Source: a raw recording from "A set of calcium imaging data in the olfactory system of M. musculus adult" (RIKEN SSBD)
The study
The authors use in vivo two-photon GCaMP imaging of olfactory sensory neurons and of mitral/tufted cells, comparing activity during nasal airflow and during odors at several dilutions. Many recordings are narrow strips scanned at about 28 Hz to follow single sniff cycles.

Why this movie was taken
It is one trial of a concentration series that also has blank, acetophenone-mixture and other guaiacol-mixture trials. A tracheotomized mouse gets artificial sniffing (one cycle per 0.6 s, inferred) and a mixture containing guaiacol, 1:300 (from the label 'Guamix300'; proportions unknown). GCaMP3 reports calcium in mitral/tufted cells, probably their dendrites in glomeruli (inferred). Both panels show the same 509 x 24 µm strip: top, fluorescence (gray); bottom, dF/F against the mean of 48-53 s (black no change, red +30%, yellow +80%, white +150% or more, blue -25%, cyan -50%). There are 207 frames, 0.106 s apart, each the mean of 3 scans, from 48.0 to 69.8 s of a 73 s recording. Odor onset was not recorded; about 55 s is inferred from sampled trials, and offset is unknown. The map is blurred by 4 µm; detector offset, motion and bleaching are uncorrected.

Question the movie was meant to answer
Does mitral/tufted cell fluorescence change during this odor trial, and if so where along the strip, when and in which direction?

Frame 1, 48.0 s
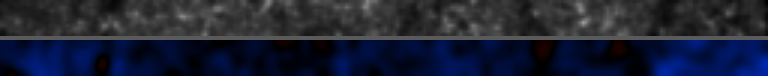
Mitral and tufted cells are the output neurons of the olfactory bulb. Each typically sends an apical dendrite into one glomerulus, where it receives glutamate from the axons of sensory neurons that share one odorant receptor. Periglomerular and granule cell inhibition shapes that drive, so an odor can excite some glomerular outputs and suppress others. Airflow itself also matters: in other work, sensory neurons follow rhythmic nasal airflow without odor, at least partly by mechanosensation, which gives mitral/tufted cells a sniff-locked rhythm (PMC7378796). Here the tracheotomy separates breathing from nasal flow, and the experiment asks what a guaiacol mixture adds to, or removes from, that airflow-driven activity.

The cells are now probably in their pre-odor state, about 7 s before the inferred onset. GCaMP3 fluorescence is patchy and broken by dim gaps, consistent with dendritic tufts packed into several glomeruli. Calcium signal sits slightly below its baseline mean along most of the strip, by about 3-9%, most clearly toward both ends, with only a few tiny spots above it. Such a shared dip could be a low phase of the sniff cycle, since one frame samples about a sixth of a cycle, but noise in dim tissue could also produce it.

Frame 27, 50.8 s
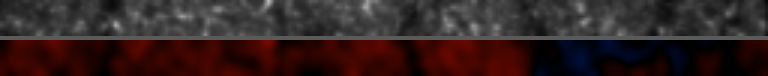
The mitral/tufted cells are cycling in what is probably still clean air, with calcium rising and falling every 0.6 s rather than drifting. GCaMP3 signal climbs above the mean across most of the strip by 49.0 s, falls below it nearly everywhere by 49.8 s, and is up again over roughly the left two-thirds at 50.8 s, as moments in a run of regular swings. These reach only about 5-12% either way, so this is baseline modulation, not an odor response. The dip at 48.0 s now looks like a low phase of that cycle.

The right end keeps different timing. It is up by 10% at 49.4 s, when the middle is slightly below its mean, and is already back near its mean at 50.8 s, when the rest is up. It leads mid-strip by roughly 0.15-0.2 s in cycle after cycle. Glomeruli whose receptors respond differently to airflow, or with different local inhibition, could peak at different sniff phases. A uniform detector offset cannot explain this mismatch, and the tufts hold their position too well for uneven motion to do so.

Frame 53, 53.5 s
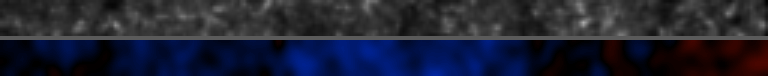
The mitral/tufted cells remain in their airflow rhythm, probably before odor arrives: calcium keeps swinging both ways by about 5-14%, with no sustained rise or drop. Peaks return every 0.6 s in all but the weakly modulated block second from the right, matching the artificial sniff directly, so similar patterns such as those at 50.8 and 52.6 s are simply three sniffs apart.

The strip divides into blocks that shift at different phases. At 53.1 s mid-strip sits near its mean between elevated neighbours; at 52.1 s it is slightly up while the right end is clearly down. Block edges match dim gaps in GCaMP3 fluorescence, and the blocks are roughly 65-110 µm long, the end ones cut off by the field, so they are probably six separate glomeruli. The right end peaks first, the left end about 0.05 s later, and mid-strip last, about 0.15 s behind the right end. The blank trial shows the same lead of the right end over mid-strip, so this order belongs to the airflow response of each glomerulus. Receptor airflow sensitivity or local inhibition could set each phase.

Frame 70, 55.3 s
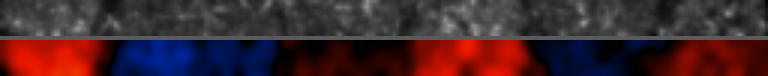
The guaiacol mixture has probably just reached the sensory neurons, and the mitral/tufted cells of some glomeruli respond before others. Until 55.0 s the airflow rhythm holds: the central glomeruli dip at 53.5, 54.1 and 54.7 s and rise in between, at the 0.6 s sniff. The right end leads mid-strip by about a quarter of a cycle, so it is already up at 53.5 and 54.1 s while mid-strip is low.

By 55.3 s calcium climbs by roughly 25-30% in the left-end glomerulus and in the one right of centre, more than twice any earlier airflow swing. The same tufts brighten in place within sharp borders, so strong receptor-driven glutamate input fits better than motion. The glomerulus between them at mid-strip is slightly up when its trough is due, perhaps the start of a weaker response.

The one beside the left end is down about 9%, just past its deepest earlier dip of 8%, so inhibition isn't shown yet. The right end's rise, about 12%, still matches the top of its usual range. In the blank trial the left end, right of centre and the right end also rise by 13-19% at this moment, so a small part of the step may come from switching the airflow; the odor-trial jump soon outgrows it. Whether these rises last beyond one sniff is still open.

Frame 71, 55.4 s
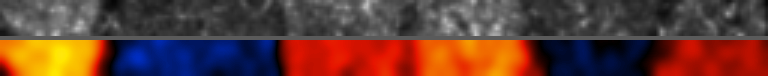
The odor-driven excitation is building fast and recruiting two more glomeruli. Within 0.1 s, mitral/tufted calcium in the left-end glomerulus more than doubles its rise, to about 65-70%, and the one right of centre reaches about 50%, both far beyond any earlier airflow swing. The mid-strip glomerulus jumps from just above its mean to about 30% along its whole length, so its small rise at 55.3 s was the start of a true response, lagging by about a frame. Weaker receptor binding to the mixture could delay its sensory input, though slow GCaMP3 kinetics make a small early rise hard to tell from a true lag. The right end reaches about 22%, twice its largest pre-odor peak, so it too is probably responding.

The glomerulus beside the left end behaves oppositely. It sits near -10%, below every earlier trough, at a moment when its sniff peak is almost due, so it is missing its upswing. The one second from the right is also slightly below its mean when it should be rising. Local inhibition driven by their active neighbours may be holding both down; loss of airflow-driven input is the alternative. Such opposite signs across sharp borders argue against a detector offset.

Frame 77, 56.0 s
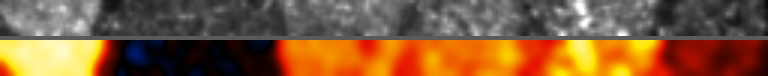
The odor response now spreads to the glomerulus second from the right, whose mitral/tufted cells switch on abruptly. Their calcium stays slightly below the mean through 55.8 s, without its usual sniff peak, then reaches roughly 25% at 55.9 s and about 50-100% at 56.0 s, highest along one bright process, probably a dendrite. The existing tufts brighten in place, so motion is unlikely. Their start comes about 0.6 s, one sniff, after the first responders. The same delay appears at 1:8100, a 27-fold weaker dilution, so slow build-up of a weakly binding odor to threshold fits poorly; early inhibition giving way fits better.

The early responders ride through the trough due in this sniff. The left-end glomerulus levels off near 115-120%, mid-strip near 45-55%, and right of centre peaks near 70% by 55.7 s, then eases. Slow GCaMP3 decay helps bridge sniffs.

The right end climbs to about 35% at 55.7-55.8 s, three times its pre-odor peaks, then falls: a real but brief odor response. The glomerulus beside the left end skips one sniff peak and sinks to about -15% by 55.8 s, almost twice as deep as any earlier trough, then rises to its mean at 56.0 s. That is a transient suppression, possibly interneuron-driven, rather than another dip of the airflow cycle.

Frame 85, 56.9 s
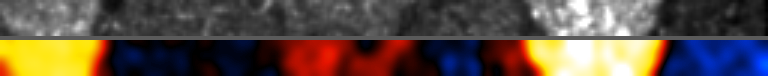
The odor response is now sorting itself out: a late-starting glomerulus dominates while an early one falls silent. Mitral/tufted calcium second from the right climbs in two steps, to about 118% by 56.2-56.3 s, then from about 90% to 135% between 56.5 and 56.8 s. That spacing fits successive 0.6 s sniffs, each adding input before GCaMP3 decays.

The glomerulus right of centre instead falls from about 55% to its mean. It misses the sniff rebound that lifts mid-strip from about 25% to 40% at 56.6 s, so this is more than a trough. Its fall is smooth and began before the late glomerulus switched on, so that neighbour cannot have started it; adaptation of its own sensory input, or inhibition from other sources, could. Mid-strip has resumed sniff-locked swings on top of its excitation, whereas the left end only eases, to about 85%.

The right end drops from its brief response to about -15% without rebounding, already below its deepest pre-odor trough and a candidate for suppression. The glomerulus beside the left end cycles again, but mostly between -10% and +5%, still a little depressed.

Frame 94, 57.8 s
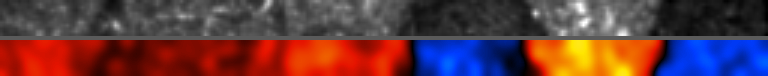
The odor response is now easing in its strongest glomeruli while suppression settles in elsewhere. Mitral/tufted calcium at the left end falls from about 85% to 25%, pausing near 50% at 57.2-57.5 s. Second from the right drops from about 130% to 80%, rebounds to about 110% at 57.4 s, then falls to about 60%, a deep swing within each sniff. Each sniff still adds input, but less than is lost. Receptor adaptation or growing inhibition could explain this, and so could odor offset if it came this early.

The glomerulus right of centre sinks to about -20%, and the right end to about -23%. Both miss the rebounds for more than one sniff and lie at about twice the depth of their pre-odor troughs, so they now look suppressed, by interneurons or by loss of the airflow drive that set their baseline. The former deepens even as its bright neighbour weakens, so direct inhibition from that neighbour is too simple.

Mid-strip and the glomerulus beside the left end keep cycling, with peaks about 0.6 s apart, and the latter's peaks are beginning to grow. The second-from-right rebound comes about 0.2 s after mid-strip's, so sniff phase still differs between glomeruli.

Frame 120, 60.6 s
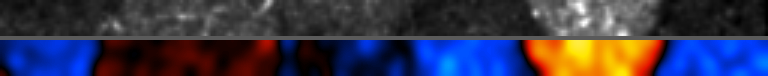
Over these seconds the glomeruli split three ways: one stays strongly driven, one is progressively recruited, and the first responder switches from excitation to apparent suppression. At the left end, mitral/tufted calcium falls from about 25% through its mean near 59 s to about -17%, and its sniff ripple fades out. Slow GCaMP3 decay could return it to baseline but not carry it below; growing interneuron inhibition, or adapted sensory input that also loses its airflow drive, could.

The glomerulus beside the left end, first pushed below baseline, now gains with every sniff: its peaks grow from about 17% at 57.9 s to 29% at 60.3 s, roughly three times its pre-odor swing. In other work, repeated inhalations can recruit glutamate input to some mitral/tufted tufts while others adapt (PMC8059884).

Second from the right keeps pulsing with each sniff, peaks easing from about 94% to 73% and troughs near 40-50%, so what looked like fading was partly sniff troughs. Mid-strip pulses too, its peaks sliding from 27% to 18%. It leads the bright glomerulus by about 0.27 s, nearly half a cycle, so the two are close to antiphase.

Right of centre and the right end stay near -20 to -27% without a rhythm, strengthening the case for sustained suppression.

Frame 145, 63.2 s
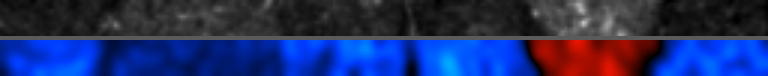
The bulb's output changes abruptly near 61 s, probably because the odor ends. Beside the left end, mitral/tufted calcium makes its largest peak, about 32%, at 60.9 s, then falls through its mean by 61.4 s to about -19% at 62.3 s. Mid-strip drops after its last peak at 60.8 s to about -21% and loses its rhythm. Second from the right also steps down, from sniff peaks of 79% at 61.1 s to 48% at 62.3 s. The other odor trials sampled fall abruptly at about the same time, and the blank shows a small downward step soon after, which points to the end of the stimulus.

Second from the right nevertheless keeps pulsing every 0.6 s, between about 20% and 45%. Airflow therefore continues, and the silence of the others is not a stopped sniff. Persistent drive from lingering odor or slow receptor shut-off could sustain this glomerulus.

Beside the left end the rhythm shrinks to small ripples, which are growing again by 63.2 s. Mid-strip, the left end, right of centre and the right end are flat at about -24 to -31%. A post-odor suppression, through interneurons or sensory input too adapted to follow airflow, fits this better than uniform dimming, because a thin process at mid-strip's border stays much nearer its baseline.

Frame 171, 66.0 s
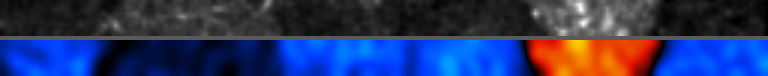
One glomerulus is recovering its airflow rhythm and another has never lost it, while the other four stay suppressed. Second from the right, mitral/tufted calcium pulses steadily with each 0.6 s sniff, peaks near 43-53% and troughs near 20-25%, with little change in its mean. Slow GCaMP3 decay cannot produce these rises, so fresh input reaches the tufts with every sniff. Since the odor probably ended around 61 s, this may be residual odor, slow receptor shut-off, or a lasting gain in the response to airflow.

Beside the left end, calcium climbs sniff by sniff, its peaks rising from about -11% at 63.3 s to +6% at 65.7 s, and its swing widening toward pre-odor size. It leads the bright glomerulus by about 0.15 s. This gradual return looks like inhibition fading or adapted sensory neurons recovering their airflow sensitivity.

Airflow clearly continues, so the left end, mid-strip, right of centre and right end, which hold near -24 to -32% with no visible rebounds, are not simply without sniffs. Bleaching explains little of their depth, since the blank trial loses only about 1-5% by this time.

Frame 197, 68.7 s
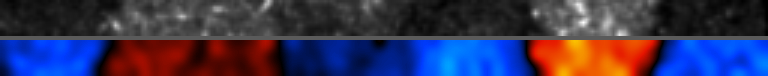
Airflow-driven activity is returning glomerulus by glomerulus, while one glomerulus stays excited. Beside the left end, mitral/tufted calcium swings around its baseline again at about its pre-odor size, peaking near 8-13% every 0.6 s. Second from the right continues at the same pace, peaks near 48-54% and troughs near 25%, with no sign of decay.

Mid-strip now follows. A first faint ripple appears near 67.0 s, and each later sniff lifts it further, with peaks of about -21%, -16% and -11% by 68.7 s. Bleaching cannot reverse like this, so its low level was mostly neural; inhibition may be waning, or adapted sensory neurons recovering. Its rhythm and its mean come back together, as they did beside the left end, which suggests that the lost airflow drive was itself part of the low baseline.

The left end, right of centre and right end stay near -24 to -32% with no rhythm, so recovery is not global. Odor offset near 61 s probably allowed it, with each glomerulus recovering at its own pace.

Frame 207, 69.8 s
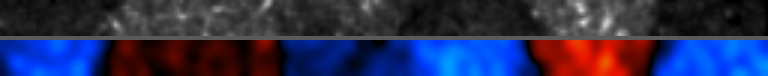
The returning activity is clearly sniff-locked, and the glomeruli keep different phases. Mitral/tufted calcium beside the left end and at mid-strip peaks nearly together at about 68.7, 69.3 and 69.8 s and dips between, matching the 0.6 s sniff. Mid-strip swings between about -20% and -7%, so its rhythm is back while its mean level stays low.

Second from the right, calcium peaks at about 54% and 44% near 68.8 and 69.4 s, roughly 0.1-0.15 s after the other two. The near antiphase seen earlier is gone, because mid-strip has shifted later by about 0.15 s, back to its pre-odor phase. Stronger odor input probably brought its cells to threshold earlier in each sniff, and that advance has now worn off. The bright glomerulus ends near 25%, a sniff trough like those before it, so a decline is not established.

The left end, right of centre and right end hold near -24 to -32% without rebounds. The trial thus ends with one glomerulus excited, two cycling and three apparently suppressed. If the odor ended near 61 s, these are aftereffects or residual odor rather than a response to continuing stimulation.

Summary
Mitral/tufted cells carry the olfactory bulb's output. Receptor-specific sensory axons excite their glomerular tufts, interneurons restrain them, and airflow can pace both. From 48.0 to 55.0 s, GCaMP3 calcium cycled every 0.6 s within about ±14%, with phase differing among six blocks that are probably glomeruli. At 55.3-55.4 s the left end, mid-strip, right of centre and, more weakly and briefly, the right end rose within a frame of each other, while the glomerulus beside the left end dipped to about -15%. Second from the right followed at 55.9 s and reached about 135% by 56.8 s in sniff-spaced steps.

Excitation then gave way to apparent suppression, at the right end and right of centre by about 57 s and at the left end by about 59.5 s. Beside the left end, sniff peaks instead grew to about 32% at 60.9 s. Near 61 s the odor probably ended: this glomerulus and mid-strip fell below baseline and nearly lost their rhythm, which then returned from about 63 s beside the left end and 67 s at mid-strip. Second from the right pulsed with every sniff throughout, between about 20% and 55% after 62 s, so airflow never stopped. Adapting sensory input and growing inhibition could together produce this sequence.

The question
Yes, mitral/tufted fluorescence clearly changes, in both directions and by glomerulus. At 55.3 s, the left end and right of centre exceed the airflow swings seen earlier. At 56.9 s, the left end and second from the right are strongly up, while right of centre has fallen back. At 63.2 s, only second from the right remains up; at 69.8 s, it is joined by a weakly positive, cycling glomerulus beside the left end, while the left end, right of centre and right end stay at -24 to -32%.

The odor is the likely cause. In the blank trial all six glomeruli keep cycling to the end, with only a brief rise of about 15-20% near 55.2 s and a mean loss of at most 4% over the last 3 s, so neither airflow nor bleaching explains the large changes. Timing remains inferred, although the blank's small rise at 55.2 s and fall near 61.5 s suggest when the stimulus switched. The acetophenone mixture trial gives a broadly similar early sequence, so it is not specific to guaiacol.

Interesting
1. The left end, right of centre and right end reverse from excitation to below-baseline calcium at different times and lose their sniff rhythm. The reversal is clear; its cause is not. In other work, suppressed mitral/tufted calcium was nearly always accompanied by suppressed glutamate input (PMC8059884), which favours adapted or reduced input over inhibition of the tufts alone. At 1:900 the left end, and at 1:8100 both the left and right ends, regain their rhythm within the recording, so recovery seems faster at weaker doses. Imaging sensory axons and tufts in the same glomeruli, then blocking GABA receptors locally, would separate the causes.

2. Second from the right starts about 0.6 s after the first responders, yet lasts longest. The delay is the same at 1:900 and 1:8100, which argues against slow build-up to threshold, and its usual sniff peak is missing first, which hints at early inhibition. Changing the sniff interval, with recorded odor timing, would test whether onset follows sniff number.

3. Mid-strip advances by about 0.13 s within the sniff during odor, so it runs nearly antiphase to the bright glomerulus, then returns to its original phase by the end. The 1:900 trial shows a similar shift. Stronger input reaching threshold earlier in each sniff could explain it. Full-rate data with recorded nasal pressure, and interneuron silencing, would test whether input or inhibition sets the phase.

